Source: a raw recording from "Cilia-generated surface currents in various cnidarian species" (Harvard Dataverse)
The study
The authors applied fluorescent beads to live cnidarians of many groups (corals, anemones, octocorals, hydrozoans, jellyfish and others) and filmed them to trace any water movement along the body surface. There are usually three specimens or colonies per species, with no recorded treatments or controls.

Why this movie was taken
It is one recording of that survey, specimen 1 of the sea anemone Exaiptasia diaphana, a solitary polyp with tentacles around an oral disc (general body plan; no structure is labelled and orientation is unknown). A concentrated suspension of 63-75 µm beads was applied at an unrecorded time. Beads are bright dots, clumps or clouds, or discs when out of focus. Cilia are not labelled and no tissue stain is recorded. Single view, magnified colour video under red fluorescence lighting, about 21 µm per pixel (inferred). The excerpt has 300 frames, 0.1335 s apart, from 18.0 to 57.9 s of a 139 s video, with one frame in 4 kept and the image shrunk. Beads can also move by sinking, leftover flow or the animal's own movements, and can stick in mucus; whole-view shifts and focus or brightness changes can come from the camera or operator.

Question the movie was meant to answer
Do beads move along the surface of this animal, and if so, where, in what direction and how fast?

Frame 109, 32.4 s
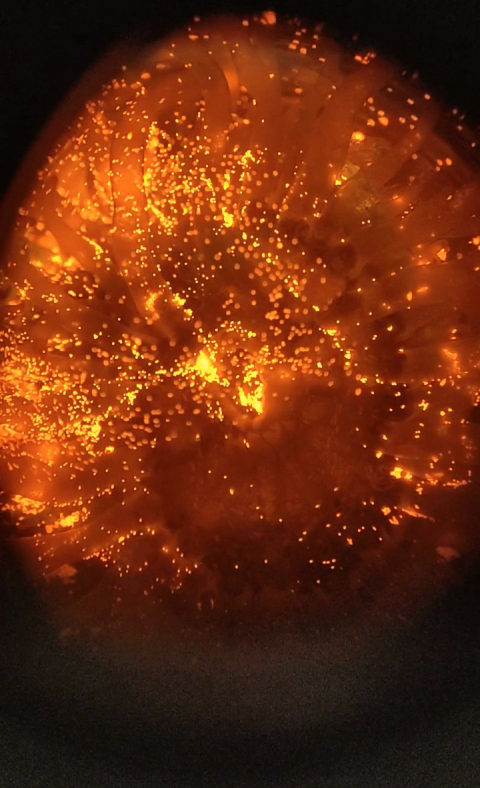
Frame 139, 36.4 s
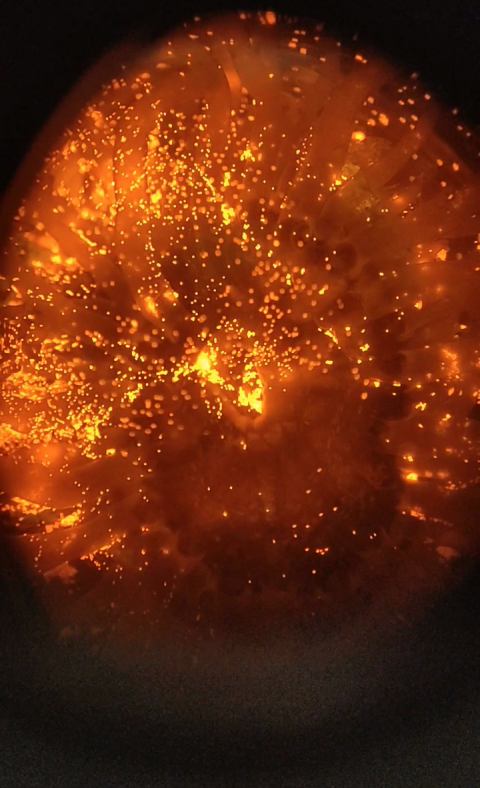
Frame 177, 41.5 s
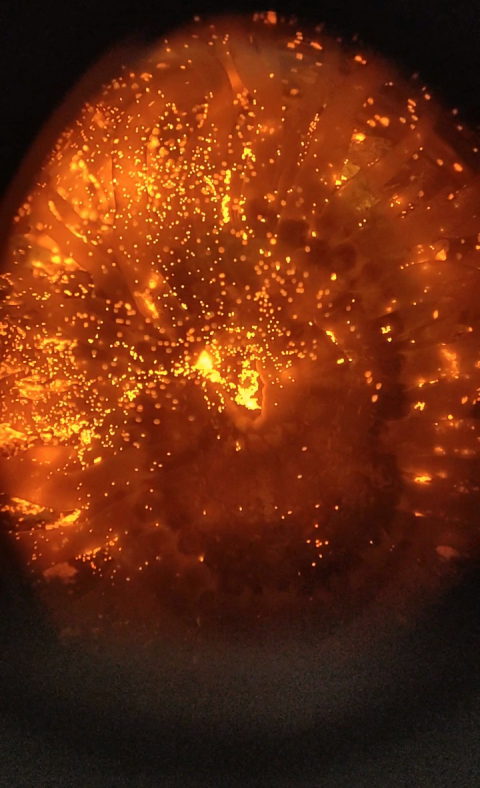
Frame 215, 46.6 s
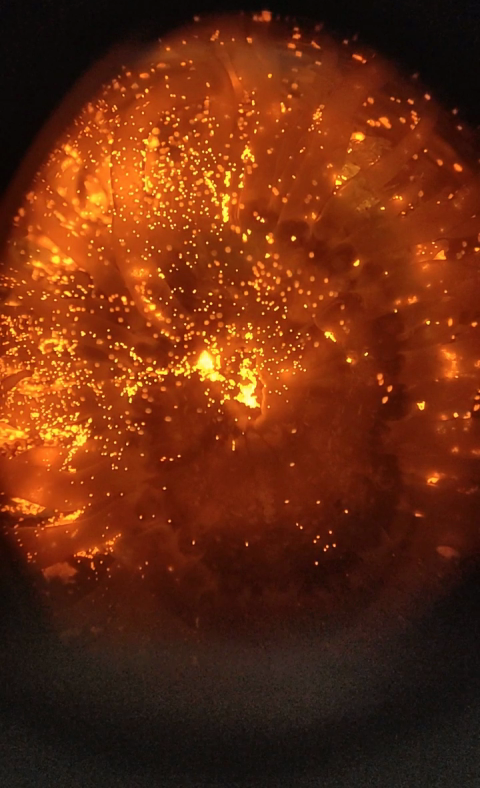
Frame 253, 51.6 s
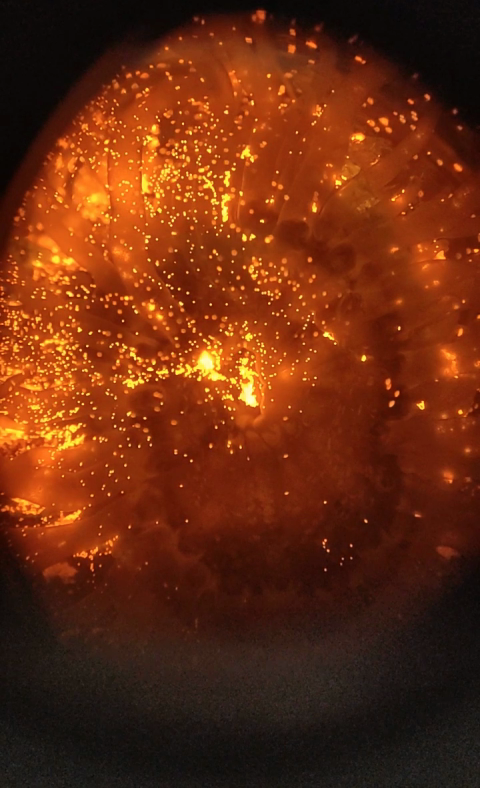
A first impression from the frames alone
Trapped beads draw away from an apparent lip and narrow into a streak while the disc still sweeps outward. Seen: the outer half becomes a compact wedge by about 32 s. A curved rim with a dark gap is exposed beside it from about 37-41 s, and between about 51 and 56 s the wedge narrows to a slim streak along the rim. The inner half stays put. Known: anemones can open the mouth and draw mucus-bound material into the pharynx, and can reject inert particles in mucus. Inference: the mouth region may be handling a mucus-bound bolus (gathering, partial intake or preparing ejection) while the surrounding disc clears loose beads, so one surface would process free and bound particles differently at the same time. No bead was seen entering, and a closing fold that hides beads would look the same.

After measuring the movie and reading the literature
Anemone mouth rim squeezes a clump of beads
In one of three sea anemones filmed, a clump of plastic beads at what looks like the mouth pulled away from the rim, and then the tissue beside it moved inward and narrowed the clump into a streak, but no bead was seen to be swallowed.

Swallowing was not tested and is not shown: the excerpt stops at 57.9 s of 139 s, the view is single, and saturated pixels prevent bead counts. What follows is one event in one of three animals.

An anemone swallows and discharges through one opening at the centre of its disc (established knowledge). Here beads lie inside a curved, grooved rim on the central mound that looks like that mouth; its identity is inferred.

The observation holds and has two phases. From about 37 to 45 s the clump's right edge withdraws by roughly 4 px while the rim stays near x=264, opening a dark gap. From about 51 to 57 s the tissue just outside the rim moves inward by up to 8 px, about 0.17 mm, while tissue farther right and at the lower edge stays put. The right half of the clump follows, the left half and the inner clump do not, and the dense area falls from about 600 to 316-331 px. Camera drift, repeated frames and saturation cannot produce that pattern. Flattening depth into one view could make covering look like narrowing, but a strand of beads really slides about 14 px.

The first reader's second half needs narrowing. Outward clearing is strong only in the first seconds. Just right of the rim, beads go inward in 27 of 31 tracks at frames 121-180, show no bias in the next interval (16 of 30), and 13 of 19 after that. Nine tracks crossed inward against one outward, but only two of the nine finished before the tissue itself moved, so entry is not established.

I judge that moving tissue narrowed the clump (about 80%). Whether this is mouth handling of a cohering mass (about 45%) or an ordinary contraction with beads in the way (about 35%) is open. Phase 1, with the rim still, favours handling; the absence of visible entry, the inconclusive glow tests and the other animals speak against it. Mucus, cilia and muscle were not measured.

In the other two specimens, clusters at the mouth seam vanished from the measured box (0 dense px by f150 and f240) and by eye were carried off. They had no comparable clump, so bead placement may explain the difference.

The source paper (PMC13111671) already reports simultaneous traffic toward and away from the mouth and mainly outward flow in this species. Exaiptasia is known to consume untreated plastic (PMC12998434). New here is only the filmed tissue movement against a bead clump, once. The rest of the video would decide: whether the streak disappears inward, reopens or is expelled.

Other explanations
1. Passive squeeze by an ordinary contraction or leaning of the mouth or disc, with no feeding role (about 35%). For: the whole flank moves, not only the rim; no intake seen. Against: phase 1 happens with the rim still. Not excluded.
2. A fold hides beads, the clump unchanged (about 10% alone; may contribute). For: smooth, bead-poor tissue fills the gap; area falls 46%. Against: the strand slides about 14 px; two-sided halo test inconclusive.
3. Preparing ejection of a bound string (about 8%). For: other animals clear the seam. Against: no outward movement of the clump by f300.
4. Drift, focus or saturation artefact (about 2%). Against: far tissue displacement 1 px or less in x (f135 on), inner clump stable.

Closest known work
Nearest: PMC13111671 (opened by passages). Same data and species; flows toward and away from the mouth. Left as new: the inward tissue movement and narrowing of a bead clump, in one animal.
PMC12998434 (opened by passages): Exaiptasia pallida consumed 83% of untreated PVC pellets, egested hours later, and is said to readily consume microplastic spheres. Differs: single pellets; no rim movement in the passages read.
PMC11816139 (opened by passages): E. diaphana eats plastic given with or coated in food. Differs: food present.
PMC13319206 (opened by passages): black coral cilia carry particles toward the mouth, some are ejected. Differs: another order; no clump.
PMC8795188 (opened by passages): a coral sheds microplastic in mucus and ingests some. Differs: no mouth close-up.
PMC10304968 (opened by passages): bacterial uptake with food in E. pallida; no mouth mechanics found.

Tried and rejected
- 'Beads cross the rim into the mouth' (9 in v 1 out): narrowed, since only 2 of 9 ended before the tissue moved and the test lines were fixed while the rim is curved and moving.
- Glow beside the streak as proof of covered beads: green falls from 138 to 99, halo test inconclusive.
- Bright bump at x=283 as beads already inside: brightens early, then flat, and later moves with the tissue; may be lit tissue.
- Bead counts: saturated and stacked.
- Whole-view drift: rejected.
- A continuing disc-wide outward sweep: rejected.

